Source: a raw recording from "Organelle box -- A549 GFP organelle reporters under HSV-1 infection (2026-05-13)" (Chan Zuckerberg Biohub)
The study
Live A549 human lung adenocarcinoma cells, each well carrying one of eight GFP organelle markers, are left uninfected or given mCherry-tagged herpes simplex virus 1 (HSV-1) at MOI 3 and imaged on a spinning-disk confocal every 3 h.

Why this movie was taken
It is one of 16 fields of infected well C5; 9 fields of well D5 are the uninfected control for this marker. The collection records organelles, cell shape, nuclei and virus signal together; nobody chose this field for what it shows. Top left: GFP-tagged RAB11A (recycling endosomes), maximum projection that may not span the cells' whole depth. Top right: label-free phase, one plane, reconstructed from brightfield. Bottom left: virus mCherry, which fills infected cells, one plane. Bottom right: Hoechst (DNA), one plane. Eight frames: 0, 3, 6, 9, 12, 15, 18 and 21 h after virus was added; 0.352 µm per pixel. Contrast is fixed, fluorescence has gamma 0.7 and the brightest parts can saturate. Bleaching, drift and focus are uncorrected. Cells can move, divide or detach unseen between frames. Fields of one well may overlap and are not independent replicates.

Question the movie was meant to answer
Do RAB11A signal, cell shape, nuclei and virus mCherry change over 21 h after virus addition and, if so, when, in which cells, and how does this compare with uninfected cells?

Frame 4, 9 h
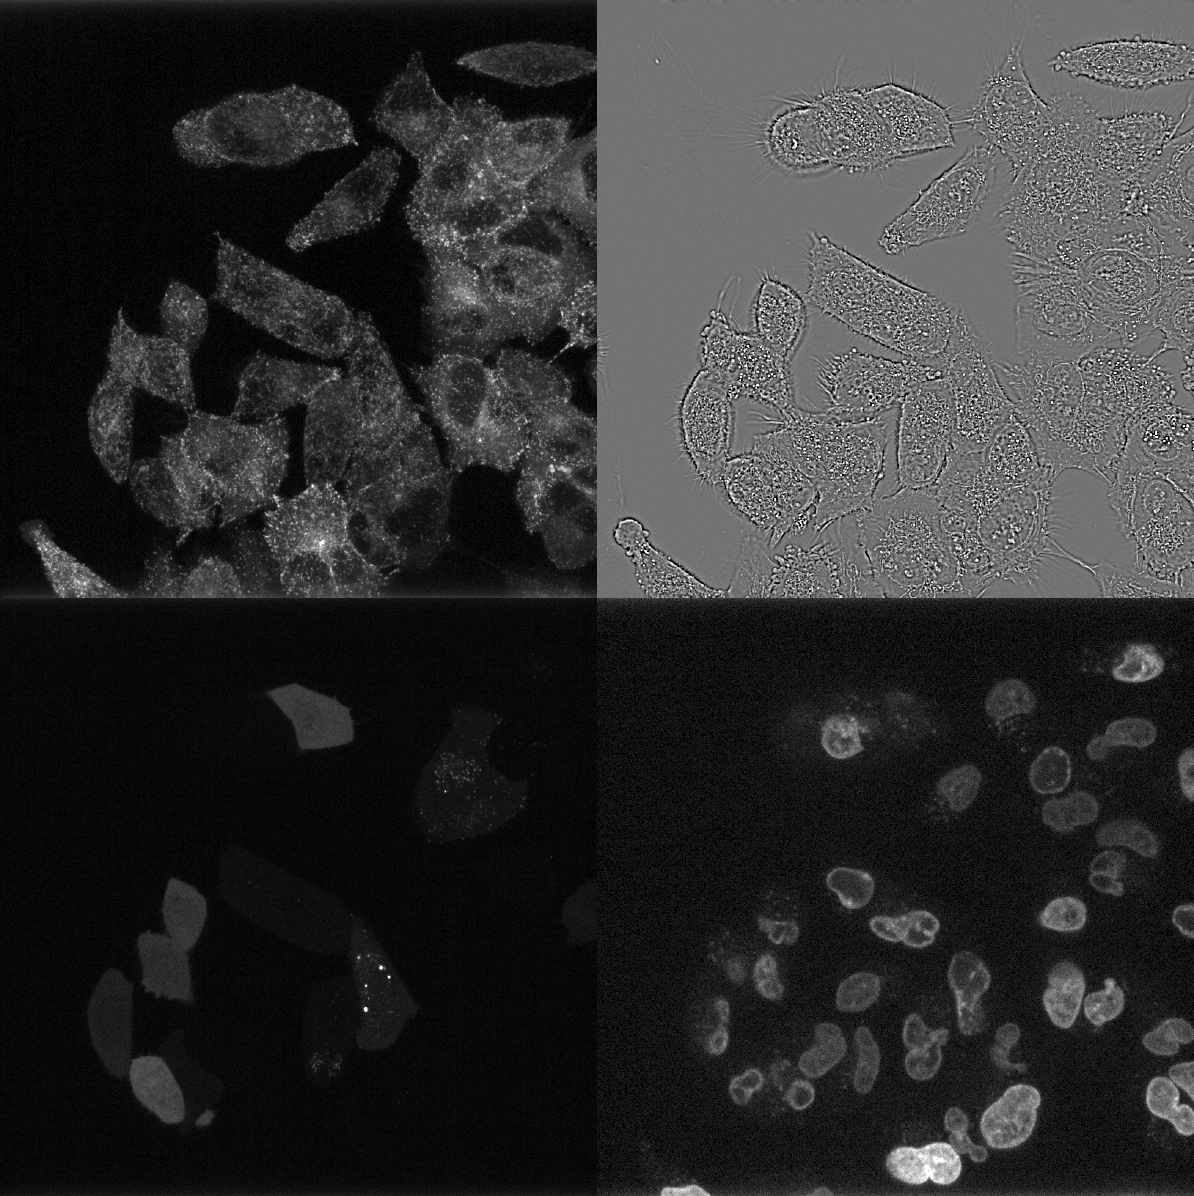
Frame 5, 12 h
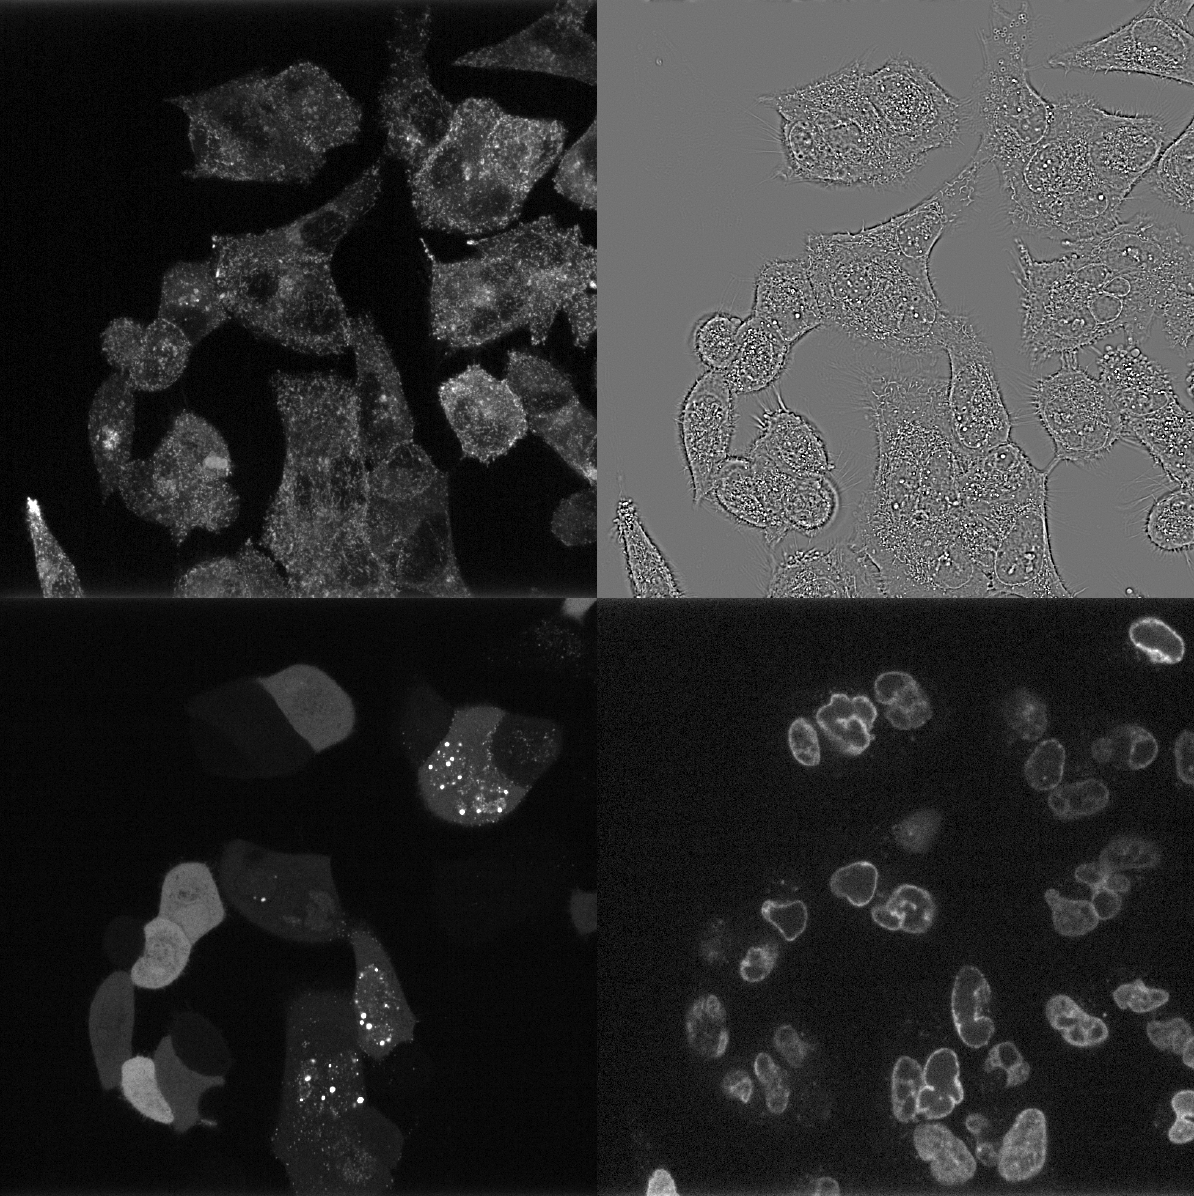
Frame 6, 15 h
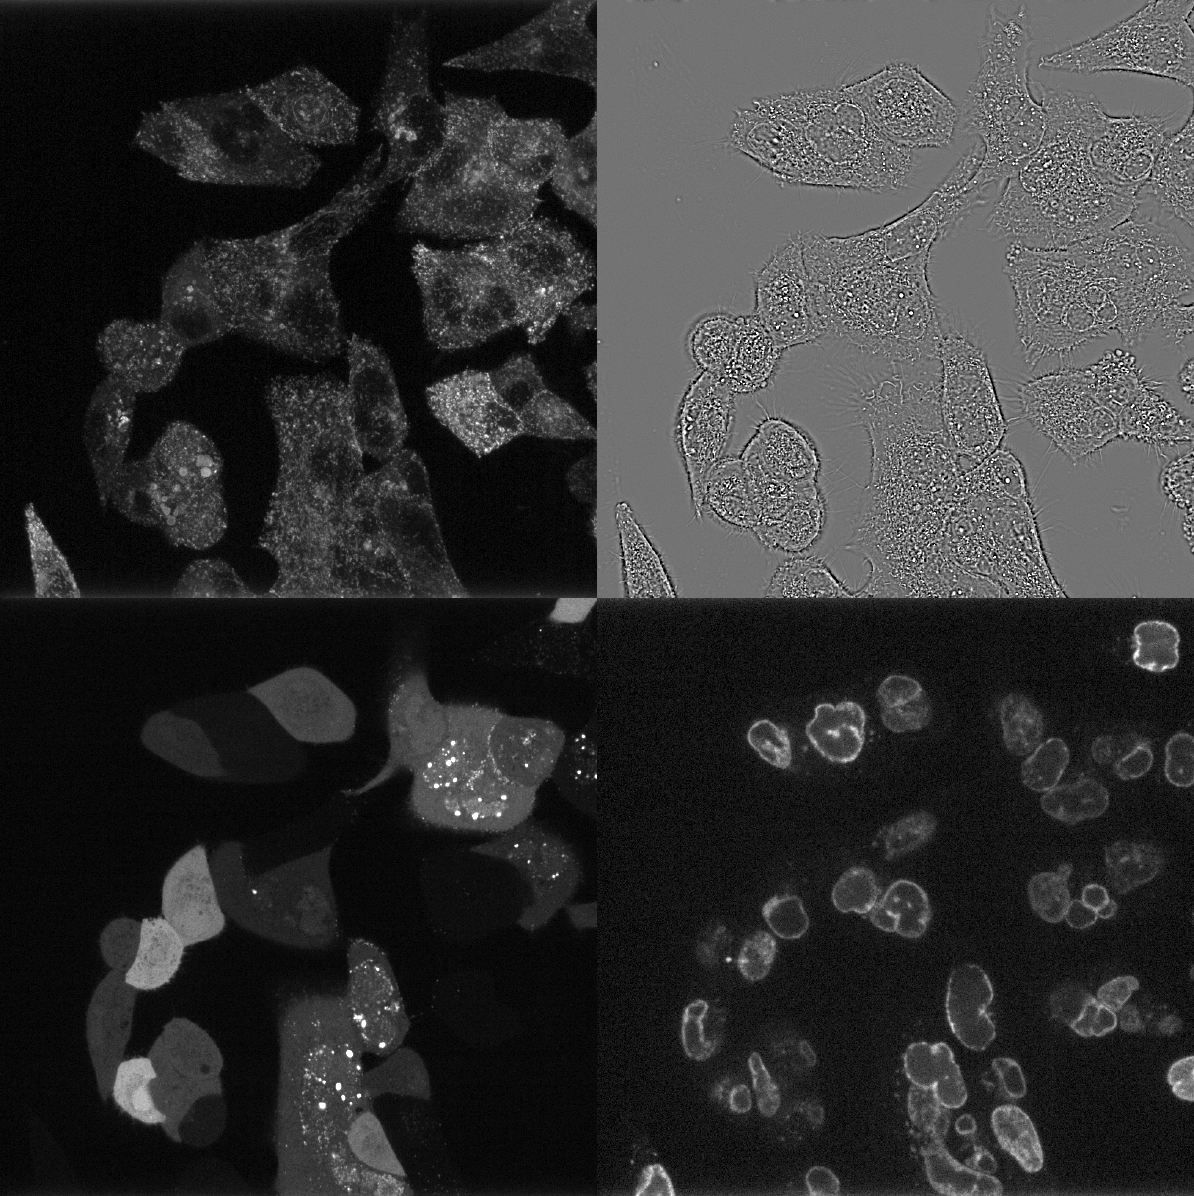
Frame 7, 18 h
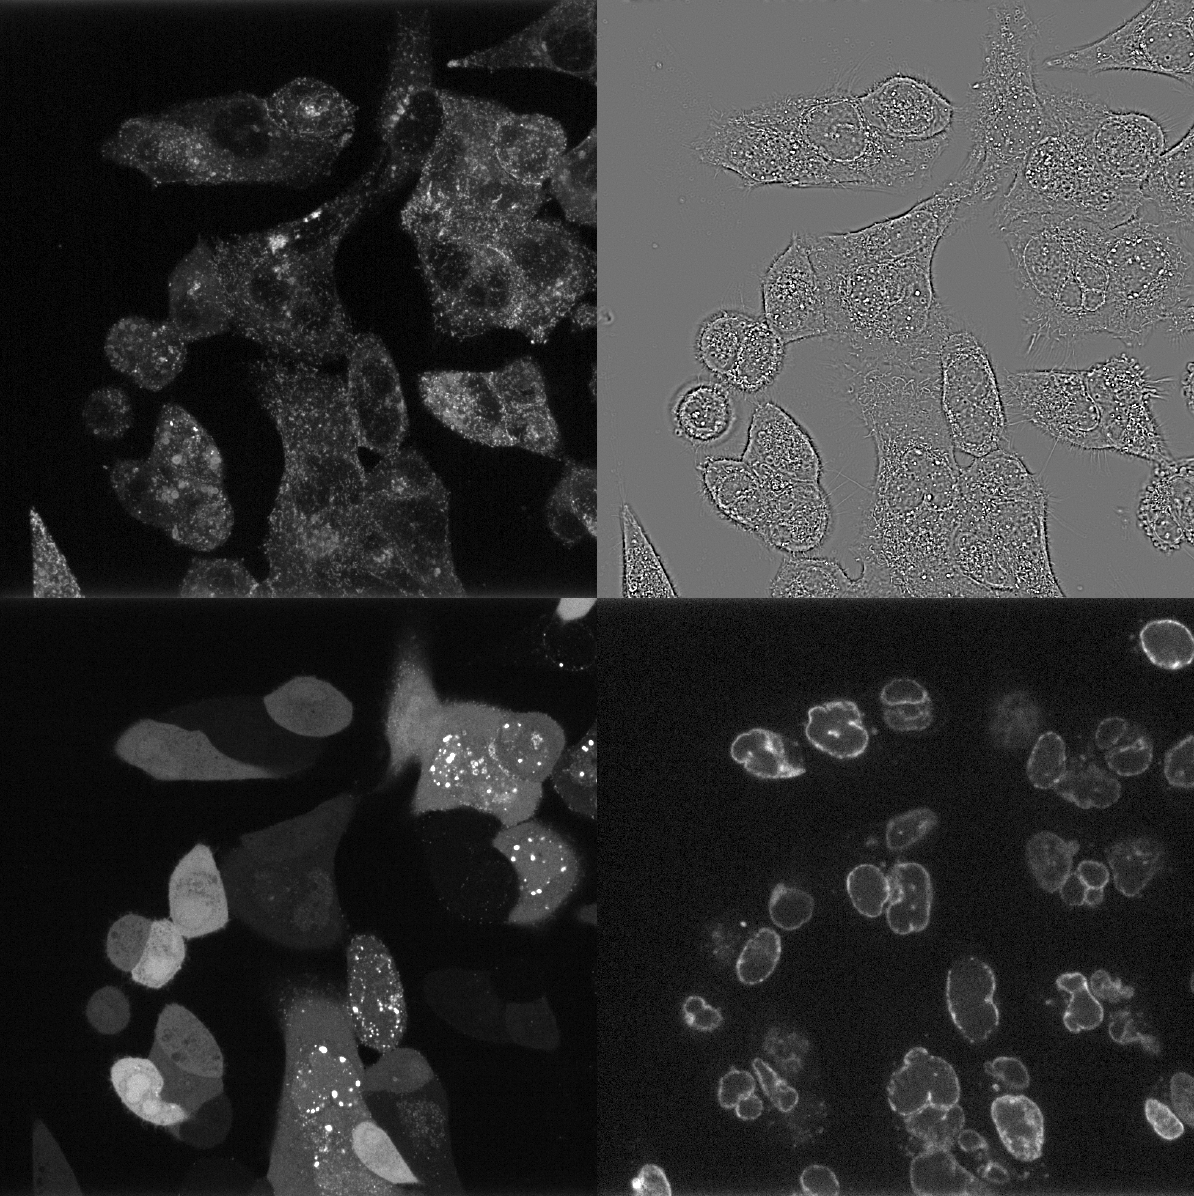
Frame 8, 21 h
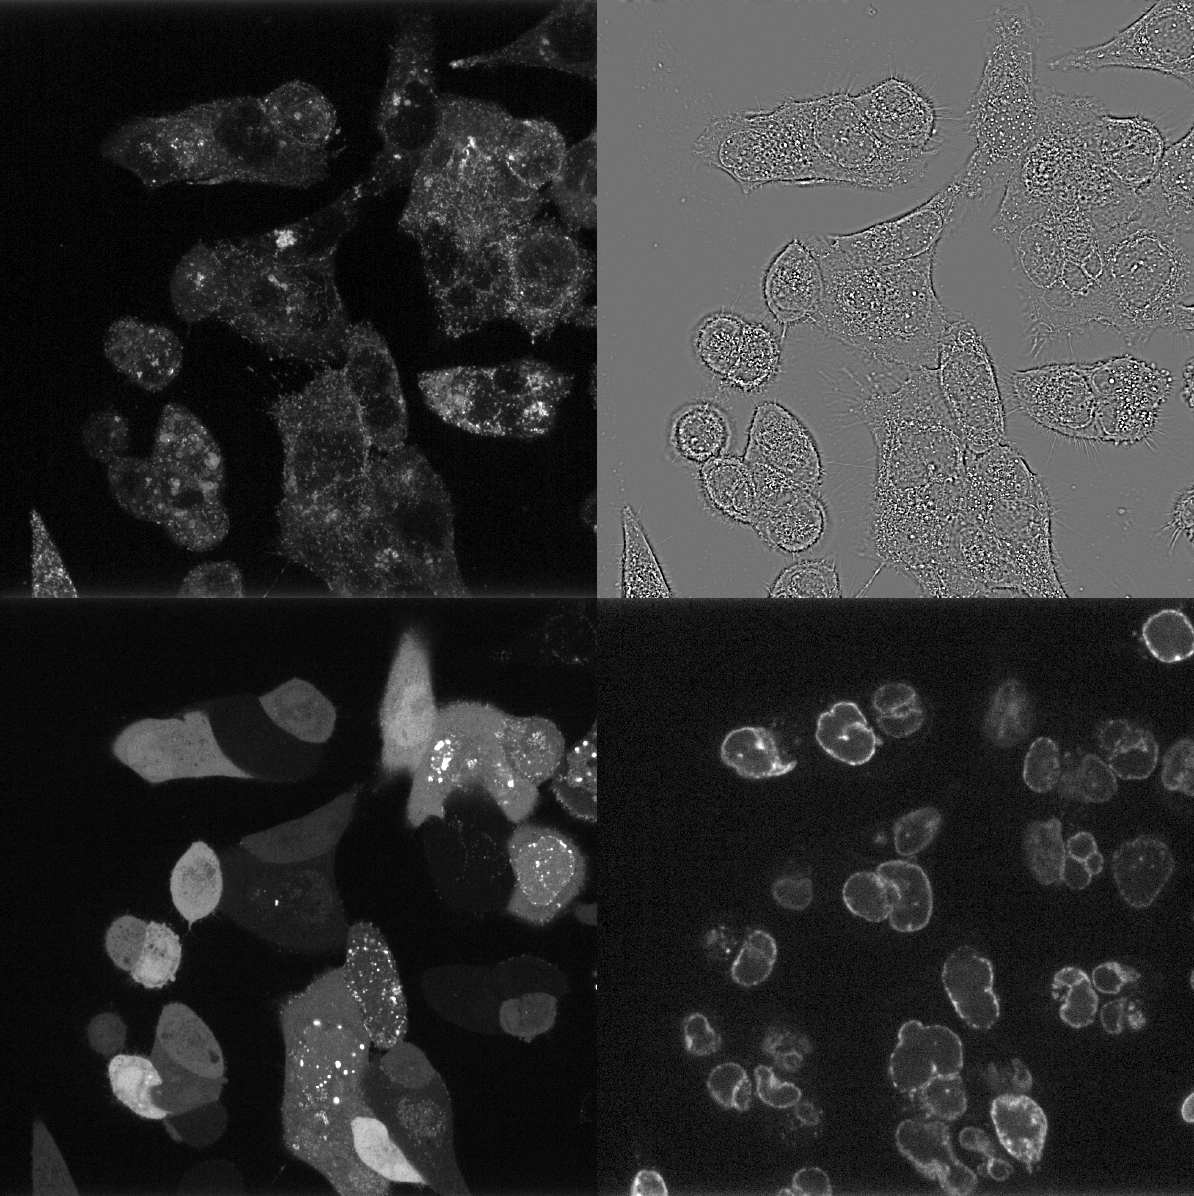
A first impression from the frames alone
MCherry inclusions redistribute from scattered bodies to a nuclear outline within 3 h. Seen: at 18 h this cell holds large scattered mCherry bodies. At 21 h smaller puncta trace the nuclear contour, and RAB11A puncta follow the same contour. Inference: endolysosomal and recycling membranes may be drawn together toward the nucleus by minus-end-directed transport or by a reorganised microtubule array, or retraction may simply press the cytoplasm against the nucleus. A whole-contour ring differs from a one-sided pericentrosomal cluster. HSV-1 is known to disrupt the centrosomal microtubule organisation, which makes nuclear-envelope-based organisation a testable idea.

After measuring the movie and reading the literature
Virus bodies inside a nucleus become smaller specks
In one infected cell, a few big bright virus-reporter bodies at 18 h are replaced at 21 h by many smaller specks, some outlining the nucleus; but most of the big bodies already lay over or at the edge of the nucleus, so there is no sign that they were gathered in from the surrounding cell.

What cannot be tested comes first: the record does not name the mCherry-tagged protein, mCherry is a single plane, and no lysosome, lamin or tubulin marker shares these cells. Mechanism is therefore inference.

The first reader saw mCherry bodies pass from scattered positions to a nuclear outline between 18 and 21 h and proposed that endolysosomal and recycling membranes were pulled to the nucleus. The visible change is real in this one cell: 16 foci become 37, smaller ones, and at 21 h the outline matches the Hoechst rim within one pixel, with 21 of 34 nuclear foci near the edge against 12.5 by chance.

The starting point was probably misread. At 18 h, 14 of 16 foci already lay within or at the Hoechst outline; the edge is blurred, and the number ranges from 9 to 15 with the cut-off. The rim share of nuclear foci was 9/14 and then 21/34, so it did not rise, although rim preference reaches significance only at 21 h. RAB11A borders the nucleus, but 1-2 um outside the mCherry peak and without punctate correlation, as expected for a cytoplasmic marker. The transport idea has no support here; it is not disproved.

Other fields point to the nucleus for bright bodies: at 18 h, 212 of 228 bright foci in four infected fields of one well were nuclear, and none appeared in two uninfected fields. Against a purely nuclear account, this falls to 211 of 259 at 21 h, and in C5_13 dimmer foci are outside nuclei in 108 of 210 cases. Published HSV-1 strains with fluorescent VP26 fusions form nuclear flecks and large aggregates (PMC3432071), so I infer a reporter of that kind.

A change of optical section could have produced much of the effect. This nucleus's edge sharpens from 0.160 to 0.239 while other nuclei do not, and its section enlarges. True break-up is possible: summed bright signal is similar in two of three measurements and falls by about a third in the other, but saturation prevents a balance. It is not a general event: 6 of 27 tracked nuclei gained foci while shrinking them, and 2 of 27 also gained rim share.

One contrast remains: PMC8673650 reports no capsid enrichment at the envelope up to 12 h, whereas this cell shows rim enrichment at 21 h. One cell in one plane cannot carry more. An mCherry z-stack with lamin and LAMP1 labels would decide.

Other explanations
1. Endolysosomal or recycling membranes drawn to the nucleus by dynein or microtubules (first reader): about 5%. Against: few or no large bodies in the cytoplasm to move at 15-18 h, no mCherry/RAB11A punctate correlation. For: RAB11A borders the nucleus at 21 h; tight masks leave up to 7 of 16 foci outside at 18 h; other cells do have cytoplasmic mCherry foci. Tubulin, dynein and LAMP1 were not imaged with it.

2. Retraction pressing cytoplasm against the nucleus: about 5%. Against: mCherry peaks at the Hoechst rim with a cytoplasmic band still around it. It could tighten the RAB11A border.

3. Change of optical section of this cell: likely contributor, could by itself produce the ring. For: edge sharpness rises here but not in other nuclei, and the section enlarges. Against as sole cause: foci also more than double and shrink; not separable in one plane.

4. Bodies lying on top of or under the nucleus in the cytoplasm: about 10%; a single plane with a blurred edge at 18 h cannot exclude it. Against: the rim at 21 h, and bright foci inside sharply rimmed nuclei of other cells.

5. Bleed-through or display artefact: about 1%; none in uninfected fields.

6. Viral particles at the nuclear envelope for egress: compatible with the best reading, unresolved at 0.352 um per pixel.

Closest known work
PMC3432071 (opened as passages), nearest: fluorescent VP26 fusions of HSV-1 form small nuclear flecks and large nuclear aggregates depending on tag, cell type and stage; one mRFP-VP26 strain aggregates late; large aggregates occasionally appear to consist of smaller entities; compared with assemblons prominent at 16 h. Same: large and small nuclear bodies in infected cells. Different: mostly immunolabelled Vero cells in the passages read, no following of one nucleus from 18 to 21 h, and our tag is unknown. Left as new: at most a one-cell change in body size with a rim pattern.

PMC8673650 (opened as passages): VP26-mCherry HSV-1 with Hoechst, spinning disk, Vero cells, 4-12 h; chromatin margination. Capsids never enriched at the envelope, whereas this one cell has rim enrichment at 21 h; later time, different cells, and our foci may not be capsids.

PMC6832731 and PMC5473834 (abstracts only): chromatin margination and capsid position.

PMC6107581 and PMC4306828 (abstracts only): budding at the inner nuclear membrane. The one RAB11/HSV-1 search gave no paper on recycling endosomes forming a nuclear ring.

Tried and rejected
Ridge tracing of the Hoechst rim at 15 and 18 h cut off the upper nucleus and then put 9 of 18 and 13 of 22 foci outside; rejected because the trace visibly misses the nucleus, but the 18 h mask remains uncertain. Hand-limited masks were used to exclude the neighbour. Pooled radial profiles peaked in the innermost bin and were uninformative. Phase at mCherry bodies: about half of the 18 h bodies sit on phase-bright granules, fewer at 21 h; this could fit dense viral bodies or vesicles and was not used. Low thresholds counted diffuse noise (62 maxima at 21 h).

